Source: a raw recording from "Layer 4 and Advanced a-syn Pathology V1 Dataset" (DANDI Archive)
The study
Alpha-synuclein preformed fibrils, which seed Lewy-like aggregates, were injected into mouse primary visual cortex (V1). Neuronal calcium was imaged there in vivo, in layer 4 at 3-6 months after injection and, in another mouse line, at an advanced stage of pathology.

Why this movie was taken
It is one of many runs collected to follow V1 activity; nobody chose it for its content. Live Scnn1a-Cre:GCaMP8s mouse, 5 months after injection; the file does not say whether it got fibrils or was a control. Two-photon imaging at 10 Hz of GCaMP8s, mainly in layer 4 excitatory neurons; it brightens when they fire and does not label aggregates. The run is labelled DG, read as drifting gratings; stimulus times are not stored. Left: fluorescence, fixed contrast. Right: dF/F of the same field against each pixel's 30th percentile in this clip, black 0% to white +112%; fine speckle is noise, embossed edges are tissue motion. The clip covers 59.6 s (150 frames, 0.4 s apart, each averaging 4 raw frames) from a 1500-frame run, so fast events are blurred. Frames were rigidly aligned and smoothed; bleaching was not corrected. Spatial scale unknown; orientation may be rotated or mirrored.

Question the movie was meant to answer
Which labelled cells in this V1 field change their calcium signal during a visual stimulation run, when, and how much do they do so together?

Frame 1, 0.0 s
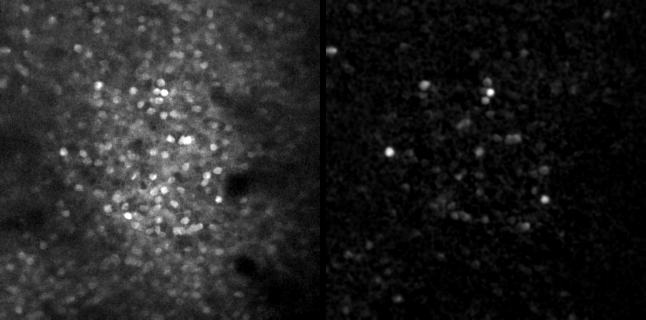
These are mainly layer 4 excitatory neurons of mouse V1, small cells packed closely together that take thalamic input and relay it, largely to layer 2/3, while inhibitory interneurons, unlabelled here, restrain them. When a neuron fires, calcium enters through voltage-gated channels and GCaMP8s brightens; the signal outlasts the spikes, so it reports recent firing rather than single spikes. Hundreds of labelled somata sit in a diffuse glow of dendrites and axons, and the round dark gaps are probably blood vessels. In mouse V1 many such cells prefer particular grating directions, so a drifting-grating run should recruit different subsets in turn. The study asks whether seeded alpha-synuclein pathology alters this activity, but this animal's treatment is unknown and aggregates are invisible here.

At the start, activity is sparse. About five somata stand far above their own baselines, one within a tight cluster whose neighbours are more weakly raised, while most cells and the neuropil stay near baseline. Some of the brightest somata, such as the central pair, are only modestly elevated, so their brightness probably owes much to indicator level or a high resting signal. One frame cannot separate a grating response from spontaneous firing, or rising calcium from decaying calcium.

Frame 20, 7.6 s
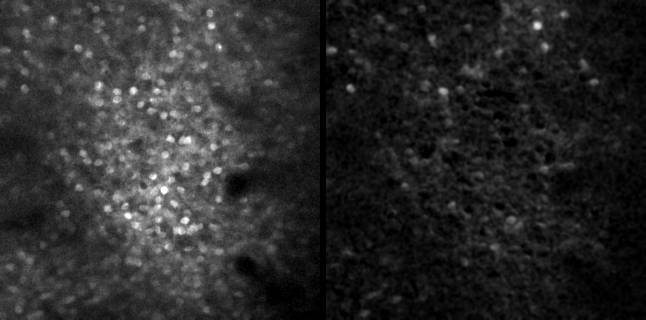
The opening ensemble is driven twice and then hands over to a different, still sparse set. Its cells dip with the dendrite and axon signal at 1.6–2.0 s and rise again by 2.4 s: the tight cluster's brightest cell falls from about 80% to 30% and recovers almost fully, as does a soma near the large vessel, while the others dip less. The cluster's lower cell has caught its neighbour by 4.0 s, and all of them fall between 4.4 and 6.0 s, so these cells share much of their timing and not only an active period. GCaMP8s signal decays within about a second, so several seconds of elevation implies continued firing rather than leftover calcium.

The diffuse signal drops across the field at 5.2–6.4 s, then rises by 7.6 s as new somata brighten, most strongly one near the upper edge. Many cells, including former cluster members, now look darker than the surrounding neuropil. Probably shared input is driving dendrites and axons while only some somata spike, as expected if the grating direction changed; a shift in arousal or focus could also contribute, and no stimulus times are available to decide.

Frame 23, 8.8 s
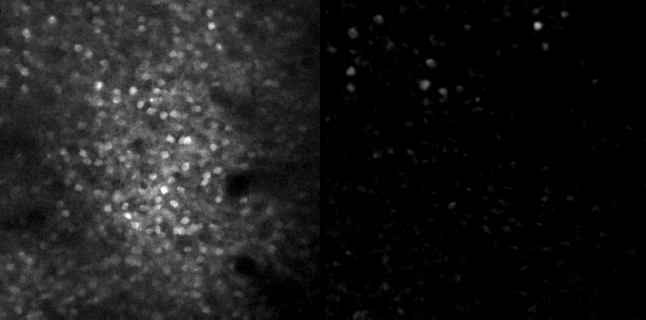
The shared activity collapses while a small set of neurons keeps firing or joins in. The diffuse signal falls at each step from 7.6 s and is below baseline by 8.8 s, so dendrites and axons probably lose common drive as the somatic ensemble sharpens. The soma near the upper edge peaks at 8.0 s and has lost over a third of its signal by 8.8 s, but stays the brightest cell. In the upper-left group, the brightest cell at 7.6 s fades while its left neighbour climbs through 8.4–8.8 s and a third cell just above it appears. Several somata near the left edge also rise, so activation is staggered rather than one synchronous burst.

Rising soma signal against falling neuropil points to cell-specific spiking, plausibly a grating-preferring subset, though spontaneous firing fits too. The dark-soma pattern at 7.6 s is gone within 0.4 s, as cell outlines smear; I would now attribute it partly to brief tissue movement, which weakens the earlier shared-input reading. Movement-linked arousal could explain both.

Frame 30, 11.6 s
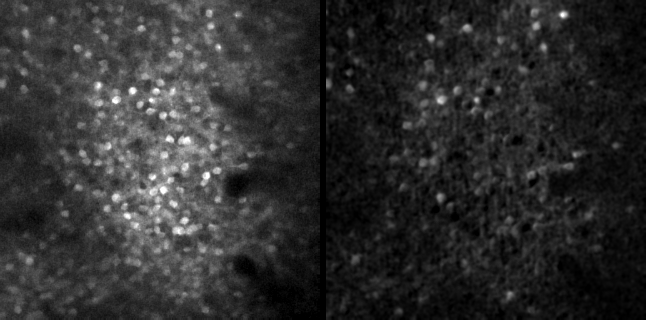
The network moves from a few active neurons to broader recruitment, with the diffuse dendrite and axon signal rising alongside. The upper-left soma that was climbing at 8.8 s peaks near 9.6 s and then fades. From about 10.4 s its neighbours rise modestly, and the one just below it climbs steadily to become the group's brightest by 11.6 s. Near the upper edge, the established soma holds at about 60% while an adjacent cell climbs past it to about 90%, so there activity is added rather than handed over. Such staggered gains over one to two seconds fit differently tuned cells, perhaps under a new grating, though spontaneous turnover is possible.

The neuropil flickers up at 9.6 s, falls back by 10.4 s, then builds through 11.6 s. The flicker is strong on the left side, about 10–13%, and nearly absent on the right, which argues against a uniform brightness change and for input to local neurites. Dark somata reappear gradually within the later rise, partly restoring the earlier reading that shared input outruns firing in many cells, although embossed edges at 11.6 s show that slight movement still contributes.

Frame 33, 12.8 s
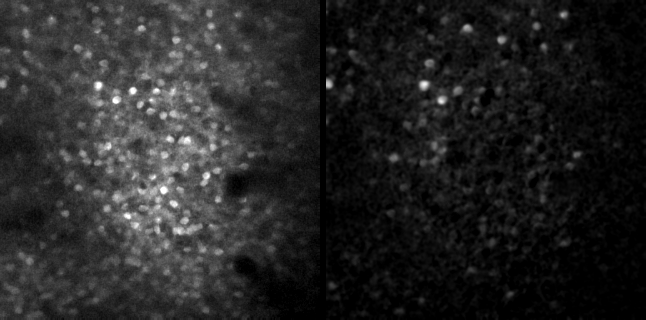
The network repeats the earlier sharpening: shared drive to dendrites and axons wanes while a few neurons fire harder. The diffuse signal halves between 11.6 and 12.4 s, and many modestly raised somata fade with it. In the upper-left group, by contrast, one cell rises abruptly at 12.4 s and is the brightest by 12.8 s, while its lower-right neighbour stays high. The cell above them rises at 12.8 s, and a soma nearer the upper edge, up since 12.0 s, holds its signal. The abrupt riser is the upper-left soma that was already raised during the first five seconds and again at 9.6 s, so the same neuron is re-recruited with different partners. That fits a preferred input returning, but three uneven episodes cannot show stimulus locking.

Most dark somata and embossed edges soften as the neuropil falls, so the contrast at 11.6 s owed something to both shared signal and movement. A small dark patch among the central-upper somata persists. It lies on the tight cluster that opened the clip, whose cells are now at or below their own baseline, so they are probably quiet; the other cells stay sharp, which makes a focus shift less likely.

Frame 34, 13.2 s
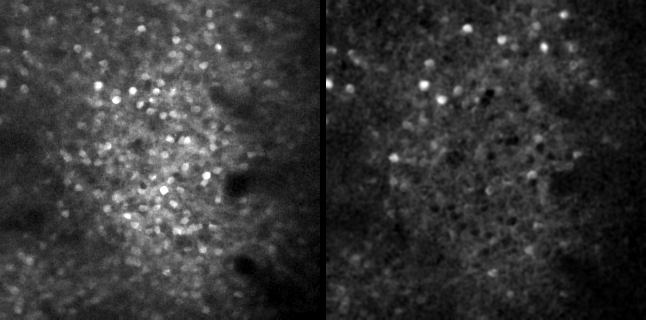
Shared drive returns abruptly: within 0.4 s the diffuse dendrite and axon signal rises from about 8% to 22% above baseline, almost equally across the field and faster than the build-up before 11.6 s. Even the large vessel gains some out-of-focus signal, so it is no control against a common brightness change, but individual neurons gain far more than the background and so do respond. One near the upper right brightens most sharply, another rises near the left edge, and a few more rise around and below the centre. The two bright upper-left neurons and the soma nearer the upper edge stay high, so this wave adds to the existing ensemble, although a small cluster below the upper-left pair fades.

Many central somata now stand out darker than the neuropil around them, probably because shared input reaches their dendrites without making them fire, perhaps through inhibition. Some bright-above-dark pairs suggest slight tissue movement as well. The sudden, widespread onset fits a new grating or an arousal change. Rising somata and neuropil together show that the opposition seen at 12.8 s is not fixed.

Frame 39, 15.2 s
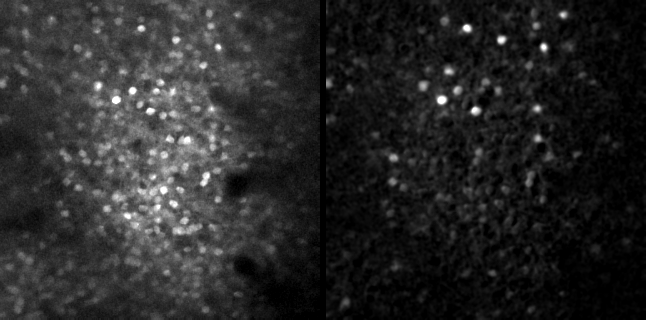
Shared drive weakens by about half over two seconds, while a sparse ensemble keeps firing and partly changes membership. Dendrite and axon signal stays near its 22% peak through 13.6 s and is still about 11% above baseline at 15.2 s, a slower loss than its abrupt onset. Four somata near the upper edge stay strongly raised, so they are probably still spiking rather than showing leftover calcium.

In the upper-left pair, the left cell fades from 14.0 s while its neighbour stays bright. A soma to their right emerges at 14.0 s and is strong by 14.4 s, when another above the pair also rises; one right-of-centre cell brightens gradually, another reaches full strength by 13.6 s, and both hold. Left-edge cells active at 13.2 s fade. Different tuning or response latency within one grating could explain this staggering, as could spontaneous turnover.

Most dark central somata blend back in as neuropil falls, supporting a contrast with shared input. The central-upper dark patch persists beside newly active cells, favouring reduced firing there over a broad focus shift.

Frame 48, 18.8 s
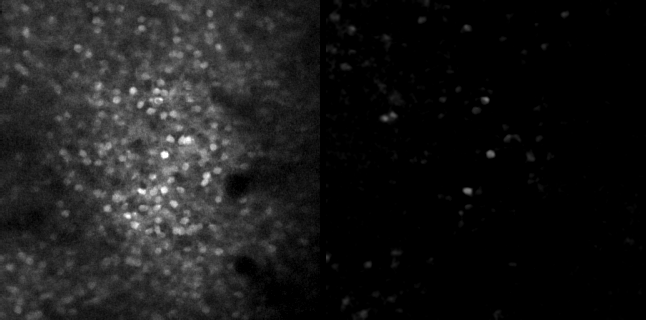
The upper ensemble shuts down nearly together, and the network falls close to silence. Shared dendrite and axon signal surges once more at 16.0 s, but the bright upper somata barely gain from it. They then decline side by side: the upper-edge and right-of-centre cells, and the later of the upper-left pair, mostly fall to half by about 17 s and are faint by 18.8 s; the other upper-left cell had begun earlier. Such a shared decline over about two seconds suggests loss of a common drive, perhaps as a preferred grating ends or adapts.

The tissue blurs briefly at 16.4–17.2 s, so movement deepens part of this loss, but the cells keep fading after the image sharpens, so the loss itself is neural. One lower-central soma fires abruptly at 17.6 s, with a faint streak that may be a dendrite, then weakens.

The central-upper dark patch disappears by 18.4 s as a ring-shaped soma there, probably GCaMP around an unlabelled nucleus, begins to brighten from 18.0 s while neuropil falls below baseline. This is the lower cell of the tight cluster that opened the clip. Returning focus may help reveal it, but its steady rise against falling neuropil points to renewed firing.

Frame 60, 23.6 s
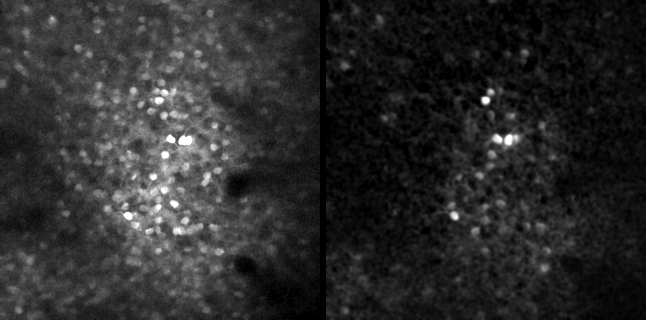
The network moves from near silence to a new mixture led by a neuron from the opening cluster. At 19.6 s almost every soma and the neuropil are at or below baseline, but the ring-shaped upper-central soma is already about 40% up. It climbs unevenly from 20.0 s and reaches the top of the measured range by 22.0 s, so it is probably firing repeatedly. Its upper-right neighbour, the brightest cell of the opening cluster, follows gradually from 22.0 s, so the two share a second active period. The central pair joins next: its right-hand group rises by 22.8 s and its left member catches up by 23.2 s, and a lower-left soma switches on at 23.6 s.

Dendrite and axon signal flickers weakly at 20.4 s, falls again at 21.2 s, then builds from 22.0 s and most strongly by 23.6 s, mainly in the densely labelled centre and below. The first soma therefore leads this shared rise, while the others join during it, as expected if common input pushes selected cells past threshold. A new grating or spontaneous reactivation could supply it.

The central pair is clearly responsive, not merely bright at rest.

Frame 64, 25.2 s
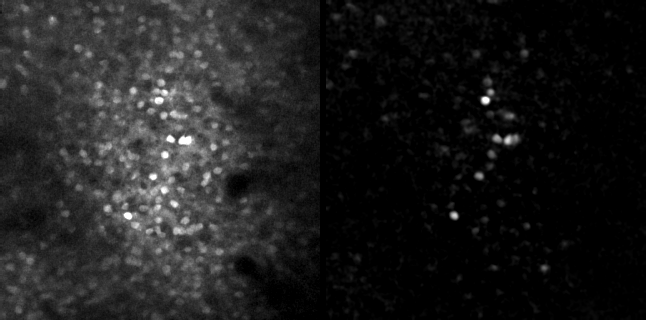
The shared drive drains away while the ensemble it accompanied keeps going, so activity sharpens onto a few neurons for longer than the common input lasts. Dendrite and axon signal falls from 23.6 s and is mostly at baseline by 24.8 s, and the weakly raised lower-central somata fade with it; some of their signal was therefore probably surrounding neuropil rather than their own spikes.

The ring cell barely weakens. The central pair dims gradually, its left member more clearly, and the lower-left soma declines slowly after about 24.0 s. Such slow losses suggest tapering firing rather than passive indicator decay. Membership still shifts slightly: a soma between the central pair and the lower-left cell strengthens to 24.4–24.8 s as neuropil falls, and a cell just above the ring cell emerges by 24.8 s.

This fits an onset-weighted network response with longer firing in preferring cells, although persistent spontaneous activity remains possible without stimulus times.

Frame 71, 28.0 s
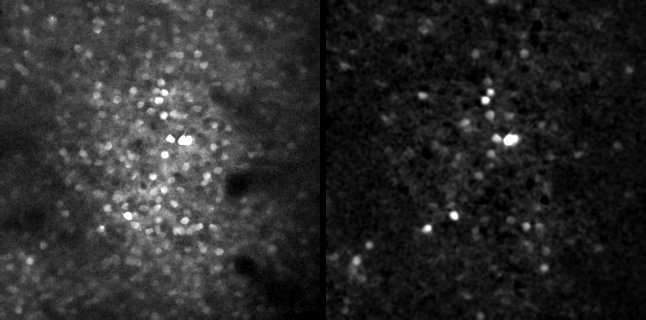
The network reactivates the same ensemble instead of replacing it, and adds members as shared drive returns. Dendrite and axon signal builds from 25.6 s, earliest in the lower part of the field by 26.0 s, then reaches the centre by 26.4 s and stays modestly raised. The lower-left soma recovers from a brief dip by 26.0 s, the right-hand cells of the central pair climb to saturation, and the ring cell's upper-right neighbour rises to match it. The tapering I described was therefore a partial lull, not the end of this ensemble's firing.

Recruitment is staggered: a few cells near the lower-left edge switch on together by 26.0 s, whereas a soma beside the lower-left cell climbs over two seconds to become one of the brightest. The soma between it and the central pair weakens.

From 27.2 s, many lower-central somata sit darker than the raised neuropil, probably because they receive shared input without firing. Sustained or renewed grating drive to similarly tuned cells fits, as does arousal.

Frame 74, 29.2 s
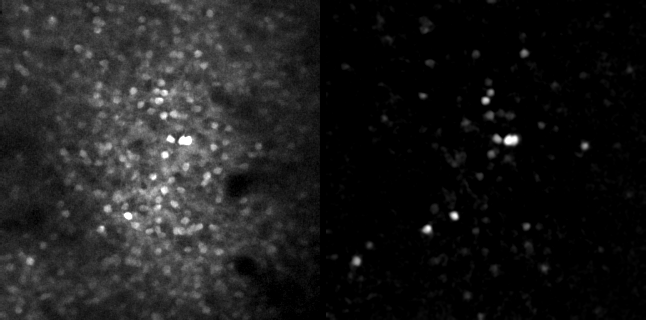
Shared drive collapses while the established ensemble keeps firing, the same sharpening as before but faster. Dendrite and axon signal is still modestly raised through 28.8 s, then falls below baseline nearly everywhere by 29.2 s. The inner right-hand cell of the central pair and the two strong lower-left somata barely weaken and the ring cell loses about a fifth, which points to continued spiking. The ring cell's upper-right neighbour, the pair's other cells and a few weak lower-right somata fade more, so support is not equal across members. One soma far to the right of the central pair fires sharply at 28.8 s and is already weaker at 29.2 s.

Cells stay sharp and in place through this drop, so it is unlikely to be movement or focus; withdrawal of an input shared by many dendrites and axons fits better. It also falls in step with the two previous troughs, at 21.2 and 25.2 s, each 4.0 s apart. Three regular troughs suggest that a repeating event, plausibly the grating cycle, paces the shared drive, though stimulus times are missing. The active somata outlast these cycles, which fits sustained drive to preferring cells or local recurrent excitation, and persistent spontaneous firing remains possible.

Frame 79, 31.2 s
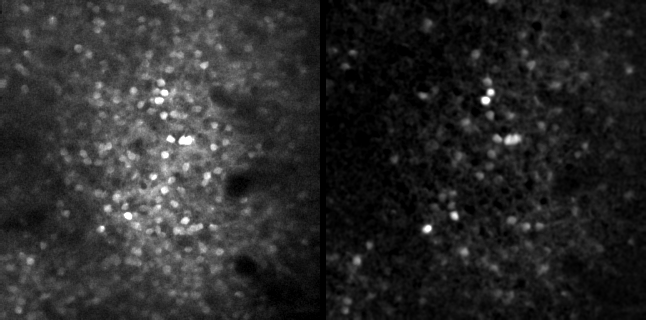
The same ensemble holds its firing while shared input is low, then common drive returns. The ring cell and its upper-right neighbour brighten together by 30.0 s, before any sustained rise in dendrite and axon signal, and stay near saturation; this further joint rise hints at shared input or tuning. Both strong lower-left neurons stay high, one dipping at 29.6 s and recovering by 30.0 s as the other edges upward. In the central pair's right-hand group, the inner cell weakens at 31.2 s as the outer one brightens; a small sideways displacement at that moment makes the exact split between such close cells uncertain. The far-right soma fades to about a fifth of its peak by 30.4 s, then partly recovers at 31.2 s, so it fires in brief bouts.

A lower-central soma emerges around 30.4 s and peaks at 30.8 s, followed by two neighbours. Neuropil signal builds from 30.8 s, first centrally and below, and by 31.2 s is strongest on the right side and weakest on the left, without lifting the established cells uniformly. A new grating or arousal fits; embossed edges at 30.8 s show that slight movement contributes to the fine contrast.

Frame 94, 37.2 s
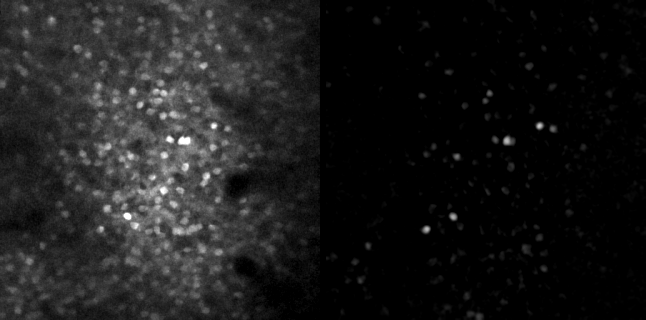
The network keeps a core ensemble firing through two waves of shared drive, then nearly everything subsides. The two strong lower-left neurons stay high through 36.0 s, while a third just above them peaks around 32.0 s, weakens, and recovers partly at 34.4 s with the second wave. A soma right of the central pair is on by 32.0 s and strongest by 35.2–36.0 s, joined more weakly by its right neighbour. The pair's right-hand group recovers from its dip by 35.2 s, mostly through its inner cell, and a soma to their lower left peaks at 35.6–36.0 s.

The ring cell outlasts its upper-right neighbour at 33.2–34.4 s, but the neighbour is stronger by 36.0 s, so the two share an active period without sharing its exact strength.

Dendrite and axon signal drops at 33.2 s, mainly in the lower field, returns by 34.4 s and is gone by 37.2 s. These troughs continue the 4-second spacing from 29.2 s, strengthening the case for a repeating drive. The core weakens sharply with the final loss but remains visible. Cells stay sharp meanwhile, so spiking probably tapers as a grating ends or arousal falls rather than slipping out of focus.

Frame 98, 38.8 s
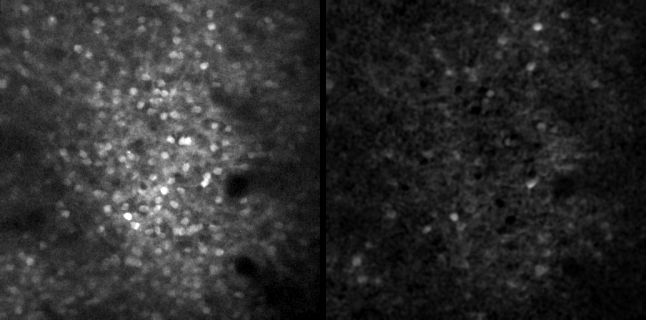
Most of the old ensemble shuts down as shared drive returns, so this rise in common input does not revive it. The central pair's right-hand cells are weak by 37.6 s and barely exceed the neuropil at 38.8 s. The soma to their right declines steadily and is still visible at 38.0 s. The two lower-left neurons fall to less than half their strength, then keep 35–50% through 38.8 s, the right one slightly stronger. These unequal declines again suggest spiking that tapers cell by cell.

Meanwhile, a soma near the upper edge emerges faintly at 38.0 s and is clearly raised by 38.4 s, before dendrite and axon signal jumps from about baseline to 13% across the field at 38.8 s. A few upper neighbours join more weakly. A handover to differently tuned cells under a new grating fits, since neuropil rises with a change in the somatic set.

A crescent-shaped soma lights up beside the large vessel with this jump. The tissue stays sharp and hardly displaced, so movement is a poor explanation for the surge; a brief arousal without visible movement remains possible.

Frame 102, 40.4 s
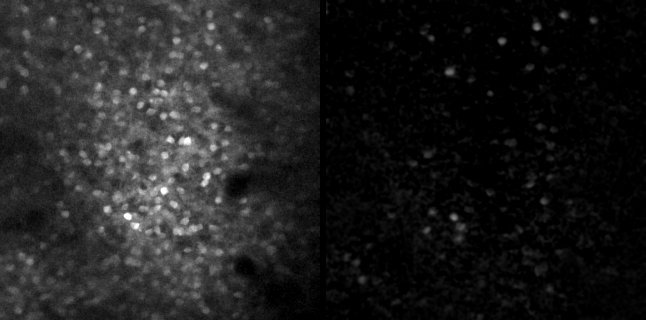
A new, sparse ensemble takes over in the upper field and partly outlasts the shared drive. An upper-left soma, faint at 38.8 s, is clearly raised by 39.2 s and peaks around 39.6 s, when several cells along the upper edge also strengthen beside the one already active. Dendrite and axon signal stays raised through 39.6 s, weakens at 40.0 s and is at or below baseline nearly everywhere by 40.4 s. The leading upper cells lose about 40% from their peaks by then, less than the shared signal, so they probably keep spiking. Differently tuned cells responding to a new grating would fit, as would brief arousal.

Two somata below the large vessel join by 39.6 s, but one fades sooner. Of the old ensemble, the right-hand lower-left neuron stays near 50% to 40.0 s, its partner fades slowly, and the central pair shows little above the surrounding neuropil. The crescent-shaped soma beside the vessel rises and falls with the shared drive and is nearly gone by 40.4 s. Cells remain sharp through this drop, which makes a change of focus an unlikely cause.

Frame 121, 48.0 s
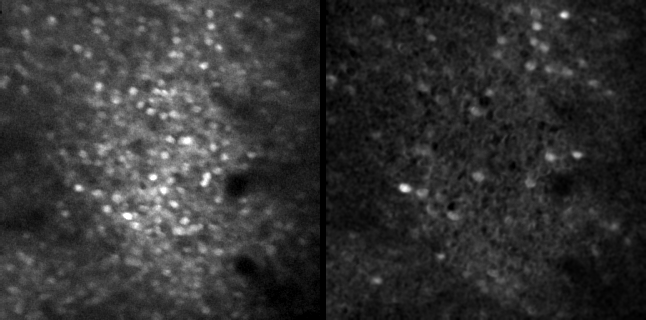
The network keeps an upper-field core active through two main waves of shared drive while other neurons come and go. Dendrite and axon signal reaches a trough at 40.8 s, rises from 41.6 s and is still up at 43.6 s, falls below baseline at 45.2 s, flickers weakly, and climbs from 47.2 s to a broad peak at 48.0 s. Two somata near the upper edge stay elevated throughout, probably by repeated spiking. The upper-left leader from 39.6 s weakens, recovers with the first wave, then declines after 43.6 s.

Firing and shared drive again peak apart. The persistent lower-left neuron barely exceeds the neuropil at 41.6 s but is strongest at 44.0 s, as the common signal wanes. Another soma at the left of the dense cluster switches on at 45.6 s, just after the trough, is very bright by 46.4 s and stays bright at 48.0 s; two cells above the large vessel join by 47.6 s.

The 40.8 and 45.2 s troughs keep roughly to the 4-second spacing, so a paced input such as a grating fits, but the tissue also blurs at 48.0 s, so movement or arousal may add to that peak. Because upper cells span both waves, my one-grating handover reading at 40.4 s is weakened.

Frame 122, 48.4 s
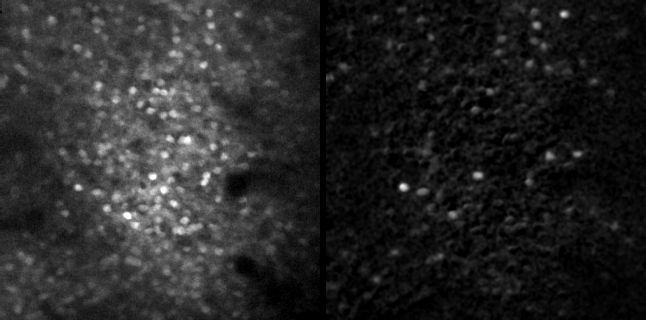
Shared drive drops by more than half within 0.4 s, while a sparse set of neurons keeps its calcium high. Dendrite and axon signal, about 18% above baseline at 48.0 s, is near 8% across most of the field, and many weakly raised cells in the upper field and below the dense cluster fade with it, so part of their signal was probably shared neuropil. The very bright soma at the left of the cluster and the upper-edge soma lose only about a fifth, and the cluster soma's weak right neighbour persists; the two cells above the large vessel also remain, weaker. Continued spiking in these cells is likely, perhaps driven by a preferred grating.

The central soma stands out more strongly, but the image at 48.0 s was blurred and at 48.4 s is still slightly soft and displaced, so that gain need not mean extra firing. Tissue movement therefore accompanies this pulse and may exaggerate its size. Brief arousal with movement could produce both, as could a stimulus-driven pulse on which movement happened to fall.

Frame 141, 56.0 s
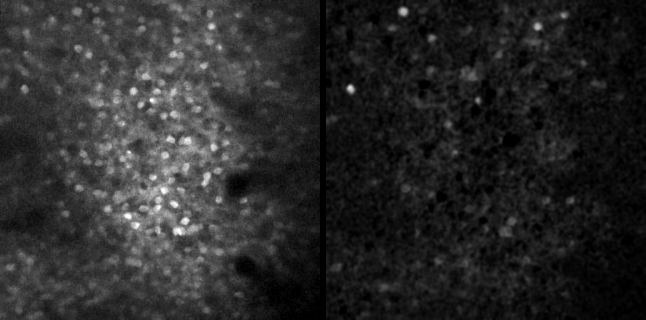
The lower ensemble hands activity to the upper field while shared drive rises and falls repeatedly. The bright soma at the left of the dense cluster loses half its signal by 49.2 s, holds there to 50.4 s, then fades by about 52.8 s, slower than GCaMP8s decay alone, so its spiking probably tapers. Dendrite and axon signal is about 10% below baseline at 49.2–49.6 s, returns at 50.8 s as several upper somata brighten, falls to a minor peak at 52.4 s and to 10–12% below baseline at 53.2–54.8 s, and is raised again by 56.0 s. These troughs again lie roughly 4 s apart.

A central-upper soma strengthens to 54.4 s while neuropil is low. An upper-left soma, strong from 51.2 s, dips at 53.6 s and peaks again at 55.6 s, so its firing follows the shared drive. A left-edge soma is newly bright at 55.6–56.0 s.

Both main rises include a diffuse patch above the large vessel, suggesting partly local input to neurites there, or out-of-focus signal. The formerly active central pair is now darker than the neuropil around it, consistent with reduced firing. Different gratings could drive this turnover, as could spontaneous activity; blur to 51.6 s shows movement early in this interval, but the later swings occur with the tissue sharp.

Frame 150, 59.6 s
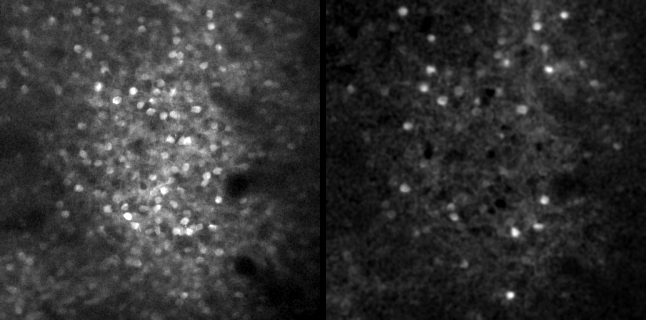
The network pauses, then recruits a widely spread ensemble. Dendrite and axon signal drains from 56.4 s to just below baseline at 57.2–57.6 s, a shallower trough than those before it but on the same roughly 4-second spacing. The left-edge soma loses most of its signal within 1.6 s, so its firing was brief, while a few upper-edge cells remain raised.

Shared drive jumps back at 58.0 s to about 15% above baseline, and by 58.4 s upper-left cells, an upper-right cell, one beside the large vessel and one near the lower edge are active. The cell beside the vessel and one of the upper-left cells were also active as the clip began, so neurons rejoin after long silence. As neuropil dips at 59.2 s, most of these hold or strengthen and somata at the bottom of the dense cluster join. Two more upper cells brighten clearly as neuropil rises again at 59.6 s. Continued recruitment through that dip points to cell-specific spiking on top of common input.

Cells stay sharp throughout, so neither the pause nor the surge is likely to be a focus change; a new grating or arousal fits. The central pair stays no brighter than the neuropil around it and is probably still quiet. The clip ends before this ensemble's duration is known.

